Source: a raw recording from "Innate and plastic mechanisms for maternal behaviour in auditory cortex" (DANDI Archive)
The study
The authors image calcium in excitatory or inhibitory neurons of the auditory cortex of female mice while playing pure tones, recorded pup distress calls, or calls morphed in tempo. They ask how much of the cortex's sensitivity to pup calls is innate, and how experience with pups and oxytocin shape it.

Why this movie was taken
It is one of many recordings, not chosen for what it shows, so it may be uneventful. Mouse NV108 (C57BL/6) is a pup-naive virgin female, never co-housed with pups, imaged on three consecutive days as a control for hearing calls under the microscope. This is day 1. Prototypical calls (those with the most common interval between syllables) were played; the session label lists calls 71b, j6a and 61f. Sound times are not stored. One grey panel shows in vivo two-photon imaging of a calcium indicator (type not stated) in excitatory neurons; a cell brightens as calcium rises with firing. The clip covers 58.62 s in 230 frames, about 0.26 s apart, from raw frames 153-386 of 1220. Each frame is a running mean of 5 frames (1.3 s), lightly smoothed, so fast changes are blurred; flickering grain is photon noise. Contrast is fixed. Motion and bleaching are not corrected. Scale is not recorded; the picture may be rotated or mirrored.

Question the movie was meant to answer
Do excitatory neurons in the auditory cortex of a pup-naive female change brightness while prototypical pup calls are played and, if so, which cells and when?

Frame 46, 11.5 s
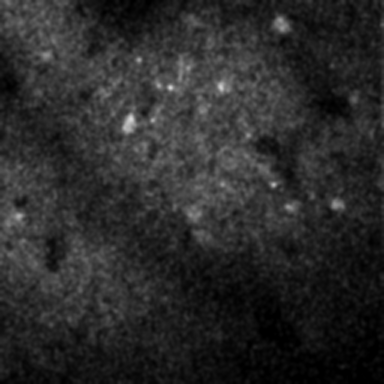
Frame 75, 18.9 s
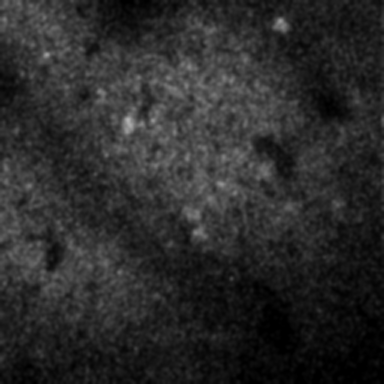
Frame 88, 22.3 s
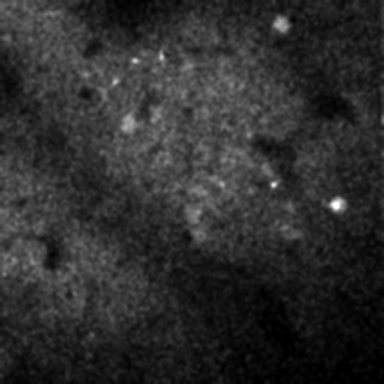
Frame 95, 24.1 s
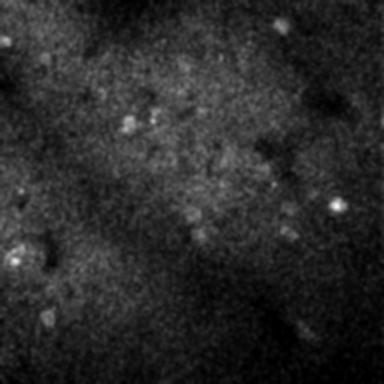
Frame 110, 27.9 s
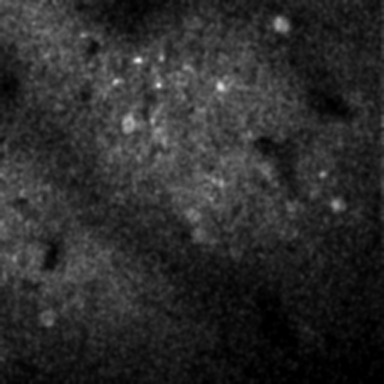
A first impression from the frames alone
The same scattered puncta appear to light together repeatedly, including a distant partner punctum beside the gap. Seen: puncta visible at 11.5 s lie at sites that light again at 21.8-22.3 s and 27.9-28.4 s, with weak remnants at 29.7-29.9 s. The punctum beside the right gap lights with them at both 11.5 and 21.8-22.3 s, far across the field. The notes linked the row at 22 and 28 s but not the 11.5 s event. Inference: these may be boutons of one beaded axon or of co-active axons from labelled neurons elsewhere. Two flares, about 10-11 s apart, come just before the presumed presentations at 12 and 22.5 s, but the one near 28 s is off schedule, so sound driving is uncertain.

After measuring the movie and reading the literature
Bright specks flash in overlapping, not identical, groups
Tiny bright spots between nerve cells in a mouse's hearing cortex flash at three moments, but a different mix lights each time (only one of eight spots is clearly lit at all three), and the distant spot by a dark gap keeps company with a neighbour across the gap rather than with the row.

Two tests come first because they limit everything else. Sound times are not stored, so nothing here can be tied to calls. And when puncta are picked without regard to later behaviour, their relighting as a group is not significant (p=0.14, 0.14 and 0.48; pair count p=0.054).

The flashes themselves are real. They are compact, return to fixed places and rise and fall over 1-3 s. The picture moves 0.5 px or less at those times, and inverted contrast yields 2 peaks against 303. The 5-frame averaging could make flashes up to about a second apart look simultaneous, but it could not create the spots. The clip is 234 of 1220 raw frames, so pairs rest on two or three events.

The set differs each time. Of eight sites, only A is clearly lit at 11.5, 22 and 28 s. B and C light at the last two, E only at the first. F, beside the gap, lights at the first two and is dark at 28 s, when the row is brightest. The compact spots near 30 s lie 7-19 px from A and B, though some signal remains near A and B themselves.

F keeps closer company with K, 55 px away across the gap. In two recordings of the same field, K is lit in 3 of 4 F flares (the fourth falls just short), all 3 K flares coincide with F, and no other of 199 sites joins F's three large flares. The row's B and C join F once in four. Against this, searching 200 sites would yield 0.6 such partners by chance; in the second recording two other sites correlate with F as well as K does, and cells flare at the same time; outside the joint flares the correlation is only 0.10 in this movie. The pairing is therefore likely, about 55% to be one process, but not proved.

The best reading, inferred, is several intermingled processes, each following its own neuron, with some shared or coincident activity. One axon through row and gap is unlikely, since B/C and F separate in most events. No fibre is visible and two nearby cells do not explain the puncta, but axon and dendrite cannot be told apart.

Co-active puncta exceed a shifted null in 4 of 6 movies, not in the other two of this mouse. The nearest paper opened, PMC12488484, already shows shared and private events along axons. The source paper could not be opened. The finding is ordinary.

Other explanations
1. One beaded axon joining row and gap: needs B, C and F to fire together; they do in 1 of 3 events here (E2), and F/K fire without them in rec_15980683. Bouton-specific events exist (PMC12488484), so not excluded; about 7%.
2. Chance overlap of independent puncta: favoured by non-significant relighting tests, AF and BF borderline, 0.6 chance partners expected for F. Against: CF p=0.005 (chosen pair), total pairs r>0.6 above null. About 50% for the row-to-F link, about 30% for F-K.
3. Dendrites of visible cells: cell (151,76) does not follow A (-0.18) or D (0.07); cell (265,171) does not follow F (-0.13). Only these two were tested; axon versus dendrite is undecided.
4. Shared population events, with or without sound: cells flare with F/K in the other recording. Sound times are not stored, so sound cannot be tested.
5. Motion, focus or noise: under 5%. Running mean: it can merge flashes up to about 1 s apart, but cannot create separate fixed spots.

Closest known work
PMC12488484 (opened, passages), the nearest: boutons on one corticostriatal axon share most calcium events and some are bouton-specific; axon pairs with r>0.7 taken as likely one neuron. Same: puncta with shared and unshared flashes. Differs: traced axons, striatum, motor learning. Left as new: only that such overlap is seen in this recording; no new principle.
PMC6974354 (opened, passages): sibling tuft branches of layer 5 cells, r=0.92, 3% branch-specific events. Same: separated spots in one plane flaring together. Differs: reconstructed cells, visual cortex; F-K at 0.55-0.70 is lower.
PMC5614559 (opened, passages): thalamic boutons in mouse auditory cortex, locally mixed tuning. Differs: labelled thalamic axons, tones.
PMC6664352 (not opened, abstract): review of soma, dendrite and axon calcium signals.
PMC8387235 (opened, passages): pup-call responses by photometry and units; no puncta.

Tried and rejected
Needed but impossible: sound alignment (times not stored), unaveraged raw correlations, depth stack or fibre tracing, physical scale. Came out against or empty: relighting templates; pair count p=0.054; fibre in seed-correlation maps, only isolated peaks; pair excess in the second recording of this field, within its null; search-corrected F-K partner test, 0.6 expected by chance. Two cells as parents of F, A and D: no correlation. First registration of other movies failed on a software argument, redone in a check.

